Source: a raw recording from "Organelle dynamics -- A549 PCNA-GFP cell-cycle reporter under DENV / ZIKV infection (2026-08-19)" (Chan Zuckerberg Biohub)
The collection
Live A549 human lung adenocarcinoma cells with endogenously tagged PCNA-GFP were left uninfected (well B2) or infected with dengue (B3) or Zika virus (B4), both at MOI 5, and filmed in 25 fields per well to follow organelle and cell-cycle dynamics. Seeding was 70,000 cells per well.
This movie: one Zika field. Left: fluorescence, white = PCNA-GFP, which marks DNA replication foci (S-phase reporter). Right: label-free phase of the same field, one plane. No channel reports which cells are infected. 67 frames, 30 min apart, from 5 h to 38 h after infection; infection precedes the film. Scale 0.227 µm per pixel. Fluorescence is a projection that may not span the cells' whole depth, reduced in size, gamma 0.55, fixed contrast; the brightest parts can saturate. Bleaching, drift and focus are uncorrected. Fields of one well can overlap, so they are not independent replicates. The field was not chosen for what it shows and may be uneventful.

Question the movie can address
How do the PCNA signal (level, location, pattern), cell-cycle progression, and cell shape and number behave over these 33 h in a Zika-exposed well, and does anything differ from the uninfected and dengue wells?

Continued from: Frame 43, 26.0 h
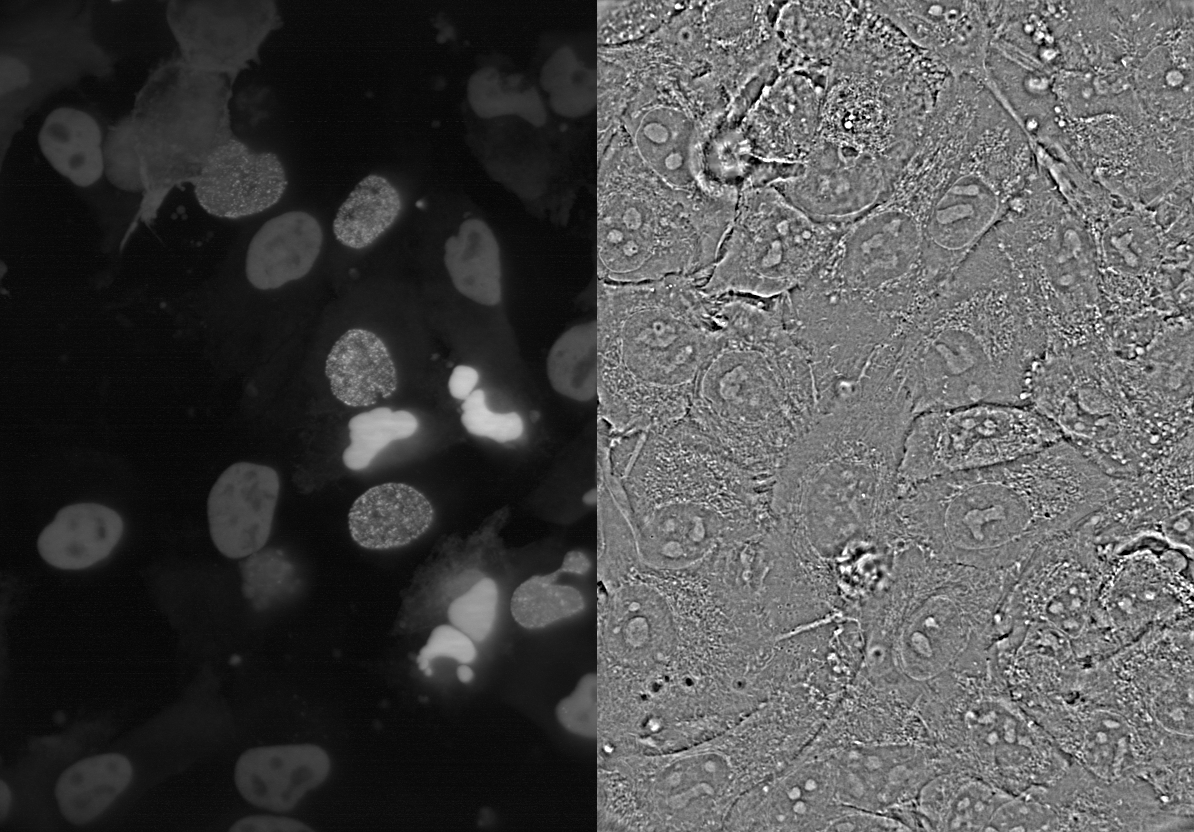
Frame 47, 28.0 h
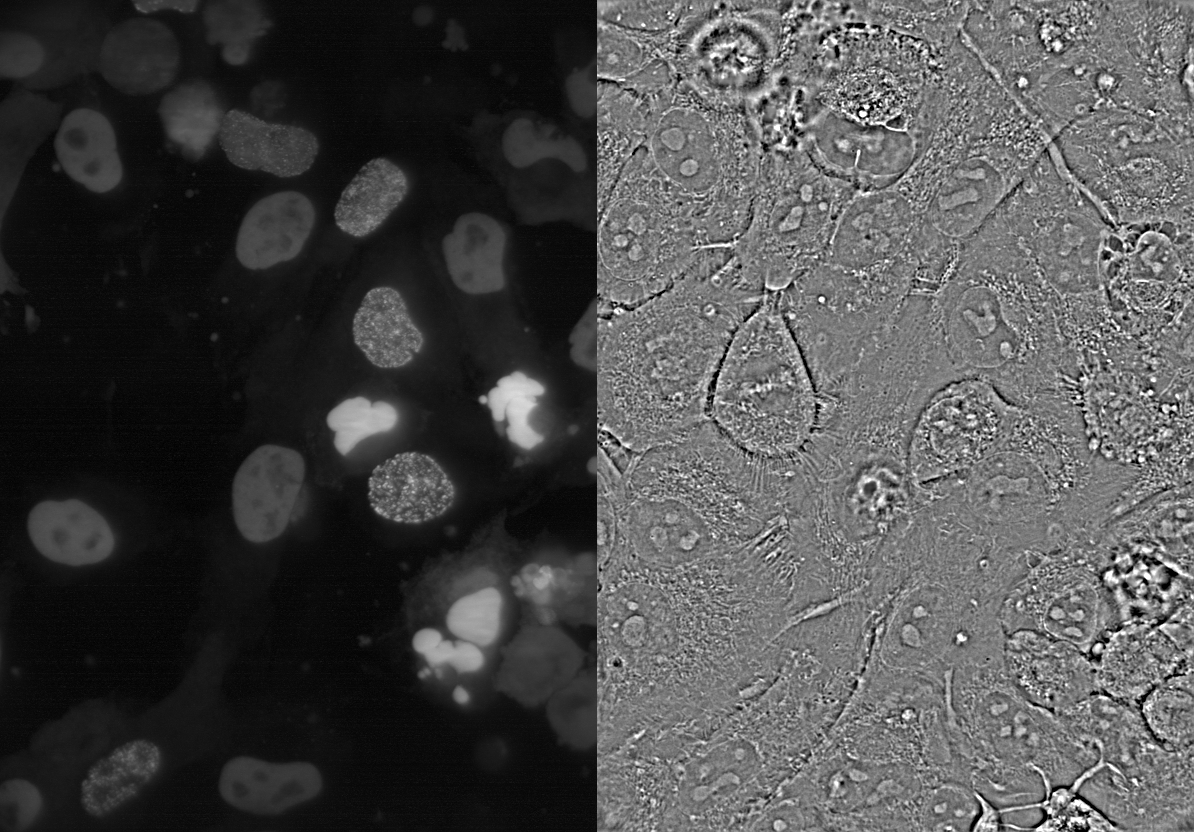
Death and division now run side by side. The two sisters born at 18.5 h die almost together without ever restoring nuclear PCNA: the one with retracted margins blebs at 27.0 h and compacts, and the other blebs at 27.5 h and shrinks. Failed recovery from mitosis therefore precedes death here, though a shared earlier injury could cause both. The lower-right nucleus with a lobe or fragment, probably the misshapen one followed since 11.5 h, loses its granular PCNA and shrinks by 27.0 h; by 27.5 h its cell is a blebbing cluster with scattered PCNA, fitting apoptosis. At the lower edge, a cell almost without PCNA-GFP retracts at 27.0 h and blebs at 27.5 h, so death is not confined to reporter-bearing cells.

The lower-right neighbour, focus-free since 25.5 h, rounds with even PCNA at 27.5 h and appears to be two daughters at 28.0 h: a G2 of about two hours. A cell without detectable PCNA-GFP pulls into a teardrop with a metaphase-like plate.

A lower-left nucleus turns from smooth to focal between 27.5 and 28.0 h, suggesting S-phase entry, while the one below the bright cluster coarsens further. The very bright nuclei crumple and bud, retaining PCNA. Infection status remains unknown.

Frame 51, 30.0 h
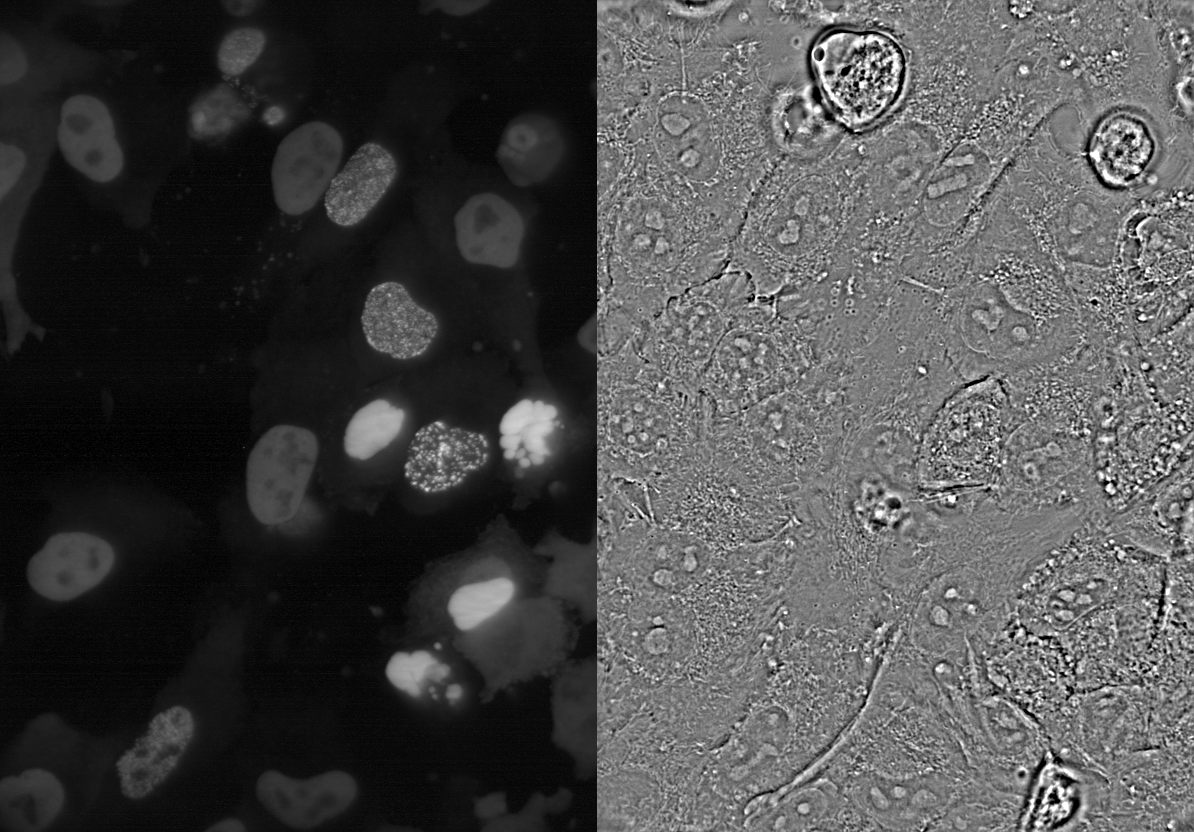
Two more cells die, one after an abnormally long stay in early S phase. The speckled nucleus beside the upper dying cells first loaded clamps at 8.0 h. It kept fine foci for about 20 h, longer than the 14 to 16 h that uninfected A549 cells in this experiment needed for a whole S phase, then lost most of them by 28.5 h without passing through coarse late-S clusters. Its clamps probably came off because stalled replication was aborted, not finished; HeLa cells under mild replication stress likewise hold an early-S pattern for about 15 h (PMC3447815). By 29.0 h it is pinched into two lobes, and by 29.5 h its cell is blebbing with shed fragments, then rounds up by 30.0 h. The kidney-shaped nucleus near the upper right edge breaks up as its cell blebs at 29.0 h and compacts by 30.0 h. Both fit apoptosis; infection remains unproven.

The teardrop cell divided by 28.5 h, and its nucleated daughters are flat by 30.0 h. The nucleus below the bright cluster reaches probable late S after about 11.5 h. One very bright nucleus regains a smooth oval, so its crumpling was reversible, while the other stays budded. The lower-right daughters spread, but at 29.5 h PCNA is still slightly dimmer in the nucleus than around it.

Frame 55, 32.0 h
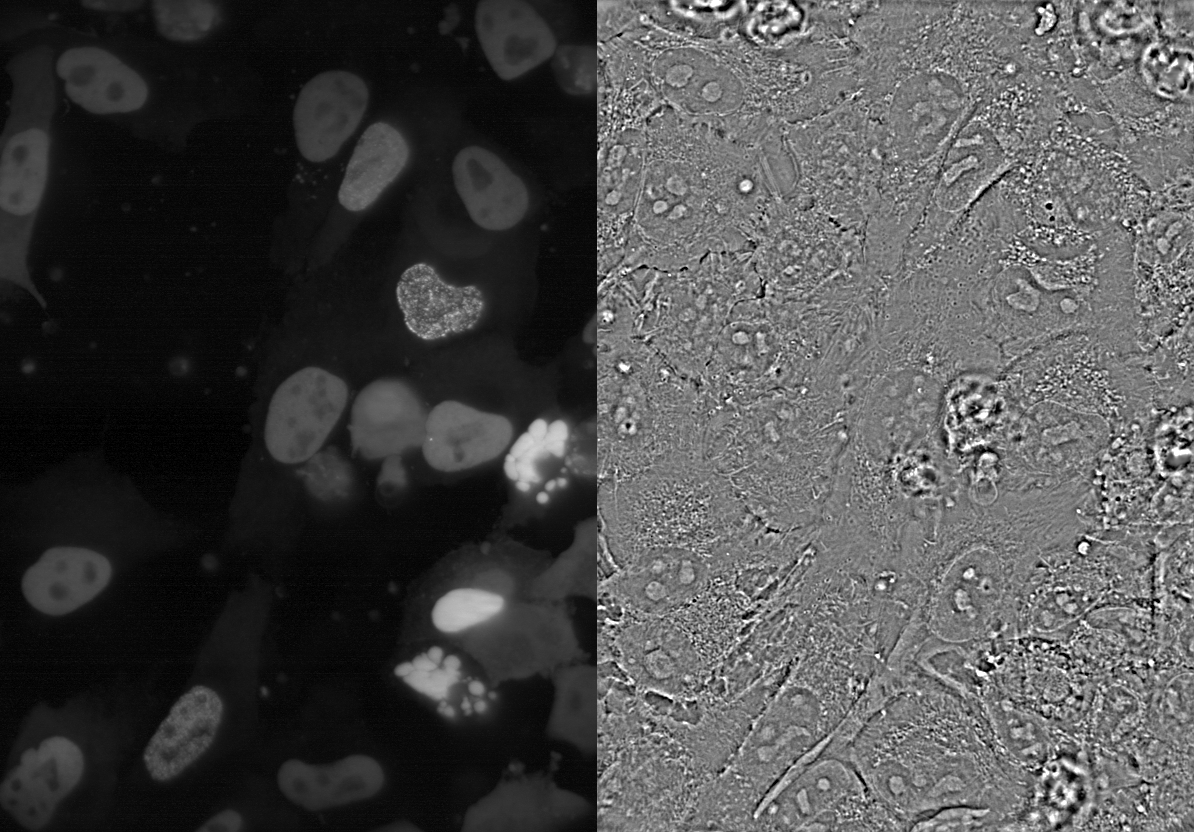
One cell completes S phase while its neighbour probably dies. The nucleus below the bright cluster reaches its coarsest late-S pattern at 30.5 h. By 31.0 h only a few clusters remain over a refilled nucleoplasm, and by 31.5 h it is nearly smooth as the clamps unload. Replication took about 12.5 to 13 h, no longer than the 14 to 16 h seen in uninfected A549 cells, so this S phase was not slowed.

Beside it, the very bright oval nucleus, formerly one of the perinuclear-signal cells, spills PCNA into a contracting cell at 30.5 h, and the cell is small and blebbed by 31.0 h. Without a plate or daughters by 32.0 h, nuclear leakage in apoptosis is likelier than mitosis; its recovered oval shape was only temporary.

An upper nucleus loses most of its fine foci from 30.5 h without a coarse stage, so replication may be stalling, though focus could contribute. The formerly notched nucleus, indented again, keeps replicating. The budded bright nuclei split into more rounded lobes. A cell without detectable PCNA-GFP rounds on retraction fibres at 31.5 h and is flat again by 32.0 h; no plate or daughters are clear, so a brief retraction is as likely as a fast mitosis.

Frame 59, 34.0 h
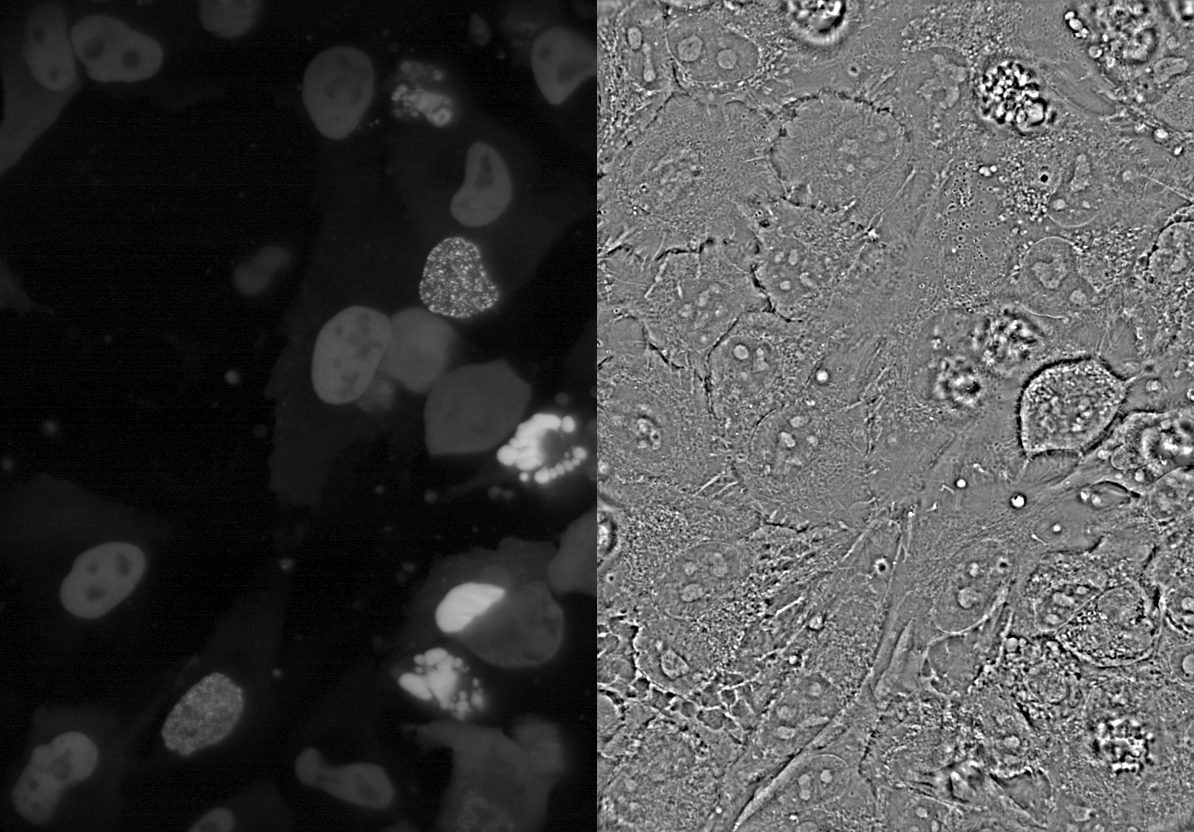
The cell whose replication appeared to stall now dies. The upper nucleus that had lost its fine foci stays smooth through 33.0 h; by 33.5 h it has shrunk and its cell is covered in blebs, and by 34.0 h its PCNA is scattered in fragments, fitting apoptosis. This repeats the order seen at 28.5 to 30 h: foci lost without a coarse late-S stage, then collapse. Aborted replication is therefore likelier than a focus artefact, though what triggers it, viral or not, is unknown.

One of the lower-right daughters born at 28.0 h also dies. Its PCNA has stayed spread through the cell; at 33.0 h it is a mass of blebs and by 33.5 h a compact, knobbly body. Its sister survives, still without PCNA concentrated in the nucleus six hours after division.

A neighbour instead appears to enter mitosis. The nucleus beside the bright cluster, probably the one that completed S phase by 31.5 h, loses its last focus by 33.0 h. By 34.0 h PCNA fills its contracted, sharply bordered cell evenly, without blebs; division must confirm this.

The formerly notched nucleus rounds out again as its foci become more distinct. About 13.5 h after they appeared it has no late-S clusters, which is late but still within the spread of uninfected cells.

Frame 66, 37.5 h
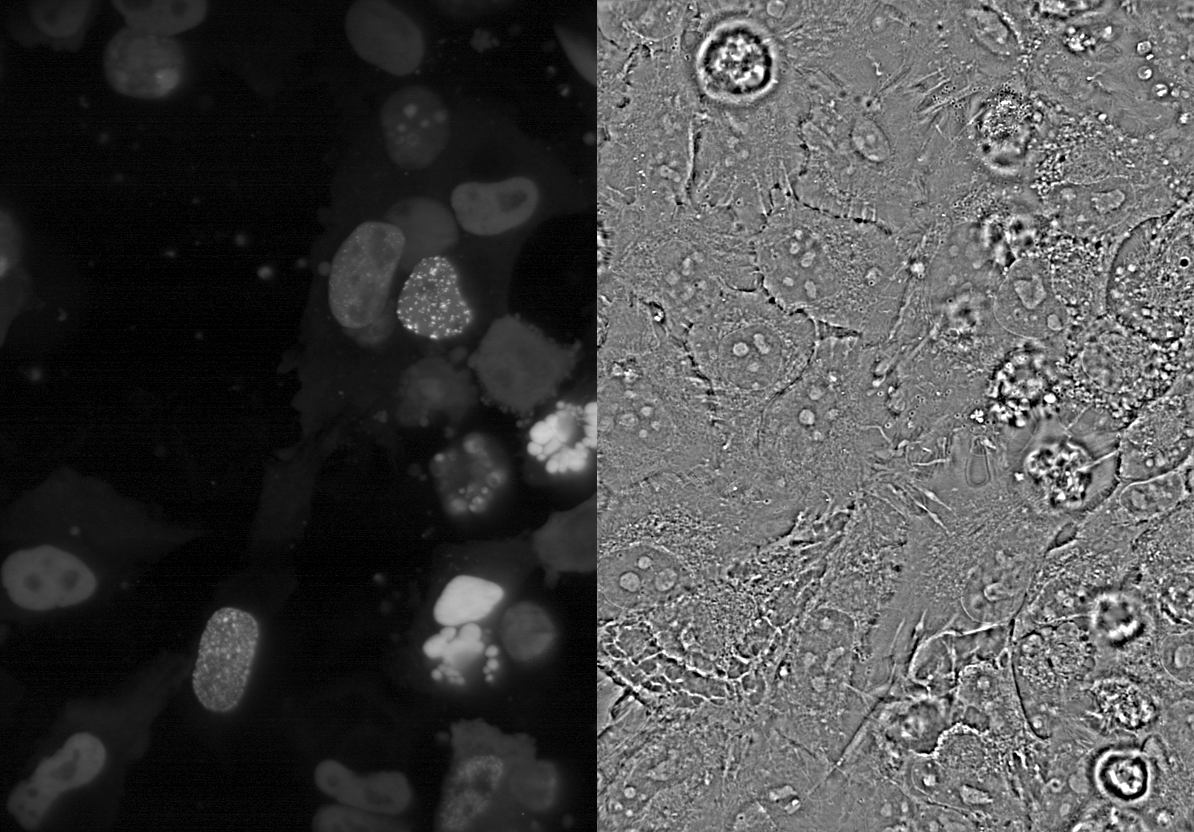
The suspected mitosis proves real, but its outcome looks mixed. The cell beside the bright cluster becomes a smooth sphere with even PCNA at 34.5 to 35.0 h and is two unequal daughters by 36.0 h, so a cell that finished S phase could still divide. Both respread with ruffled edges; at 37.5 h the larger still has PCNA spread evenly between nucleus and cytoplasm. By then the smaller one has blebbed and dimmed, suggesting early death, perhaps after faulty segregation.

The dim cell beside the lower very bright nucleus is the remaining daughter of the 28.0 h division. It contracts and blebs from 34.5 h, then becomes a compact sphere with uneven PCNA that does not divide: probably apoptosis. Both sisters of that division have thus died without regaining bright nuclear PCNA. Other rounded cells with clumped PCNA appear suddenly over flat neighbours and may be detached corpses drifting in, so I would not count them as new deaths here.

The formerly notched nucleus now carries fewer, brighter foci, fitting mid-S about 17 h after onset: later than any complete uninfected S phase, which took 14 to 16 h, but still advancing. The lower-left nucleus also keeps replicating. Infection status remains unknown.

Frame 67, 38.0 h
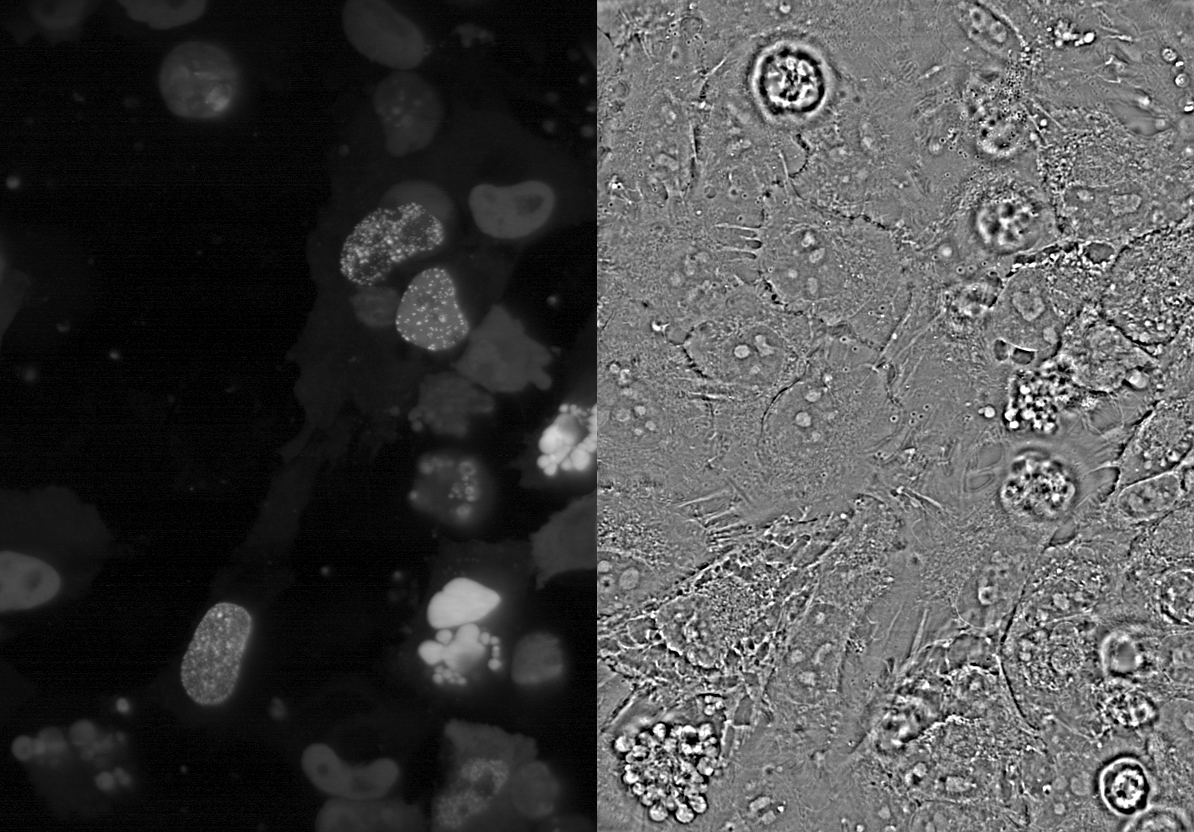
Replication start and death continue side by side to the last frame. Beside the formerly notched nucleus, a large nucleus held mostly smooth, faintly speckled PCNA at 37.5 h. By 38.0 h bright foci fill it over darkened nucleoplasm and its outline has bent, so clamps were loaded within half an hour. S-phase entry is likeliest, since uninfected cells also begin with bright, patchy foci, although the deformation leaves DNA damage possible. The formerly notched nucleus instead regains nucleoplasmic PCNA between smaller foci; partial clamp unloading is possible, but so is a focus change.

At the lower left, the cell with a smooth, lobed nucleus collapses into a mass of blebs with fragmented PCNA, fitting rapid apoptosis. The smaller daughter remains blebbed, supporting early death, while its sister stays spread with PCNA still diffuse. The round upper cell shifts over flat neighbours, as a loosely attached corpse would.

The film ends without general cycle arrest but amid blebbed bodies. Three uninfected fields hold almost none at this hour, whereas a second Zika field and a dengue field hold many, so death probably follows infection; without a marker, no single death can be assigned to it.

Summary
These A549 cells copy their DNA, divide and increasingly die over the film. PCNA clamps load at replication sites in S phase, shift from fine foci to coarse late clusters, then unload into a smooth nuclear pool in G2. In mitosis the envelope opens and PCNA fills the cell, and daughters normally import it again. At 5 h about half the clearly labelled nuclei were replicating. From 5 to 18.5 h several finished S phase and divided, often after an apparent G2 of 1 to 2 h, and daughters born up to 17.5 h refilled their nuclei. The pairs born at 18.5, 28 and 36 h did not do so while followed: both 18.5 h sisters died near 27 h, the 28 h sisters at 33 and 34.5 h, and one 36 h daughter was blebbing by 37.5 h. Completed S phases took about 10.5 h (5.5 to 16 h) and 12.5 to 13 h (18.5 to 31.5 h). Two others did not complete normally: one nucleus held fine foci from 8 to 28.5 h, then died; another was unfinished after about 17 h. New S-phase entries were still seen near 22, 28 and 38 h. The first probable death began at 10.5 h; blebbing, apoptosis-like deaths became prominent from 20 h.

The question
The movie answers partly. There is no general arrest: dense foci are present at 5.0, 12.0, 19.5, 28.0 and 38.0 h, and divisions continue to 36 h. Compared with three uninfected fields, the clearest difference is death: at 38 h blebbed or highly refractile material covers about 13% of this field, 10% of a second Zika field and 13% of a dengue field, but at most 2% of the uninfected ones (this field began near 2%, partly vesicle-rich cells). Six S phases followed in uninfected cells lasted 14 to 16 h, so completed S phases here were not slow; only the stalled or unfinished ones stand out. Late daughters also differ. Uninfected nuclei were 2.4 times as bright as cytoplasm 1 h after a division at 21.5 h, and still 1.3 to 1.6 times 2 to 2.5 h after later ones, though one late pair was diffuse at 1.5 h. Here the ratio was about 0.65 at 3 h and 0.75 at 1.5 h for the 18.5 and 28 h pairs. PCNA level varies widely between cells. Few fields and cells were compared, net number was not counted, and no event can be assigned to infected cells.

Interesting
1. Daughters born from 18.5 h keep PCNA out of re-formed nuclei, then often die. Other work shows Zika depleting TPR, Nup153 and Nup98 of the nuclear pore by 24 h (PMC7354628), so damaged import is a plausible but untested cause. Confidence is moderate that the defect is real, low on its cause, since three pairs were followed and uninfected re-import also slows late. An import reporter, pore staining and viral antigen in all wells would test this.

2. Two nuclei lost fine PCNA foci without a coarse late-S stage, then their cells blebbed (28.5 to 30 h; 30.5 to 34 h). The first had stayed in an early-S pattern for about 20 h, like HeLa cells under mild replication stress (PMC3447815). Replication may stall and abort before apoptosis; confidence is moderate. EdU pulses, γH2AX and cleaved caspase-3 with viral antigen would test it.

3. The very bright nuclei come from cells that first held PCNA in a perinuclear network. One such cell divided at 10 h and its two daughters filled their nuclei by 11 h; two others shifted PCNA inward without dividing, at about 17 h and 22 to 24 h. Some of these nuclei then budded, crumpled or recovered, and one cell died. The inward shift is clear; why it happens, and whether a weak lamina explains the budding, is a guess. Lamin imaging and myosin inhibition would help.

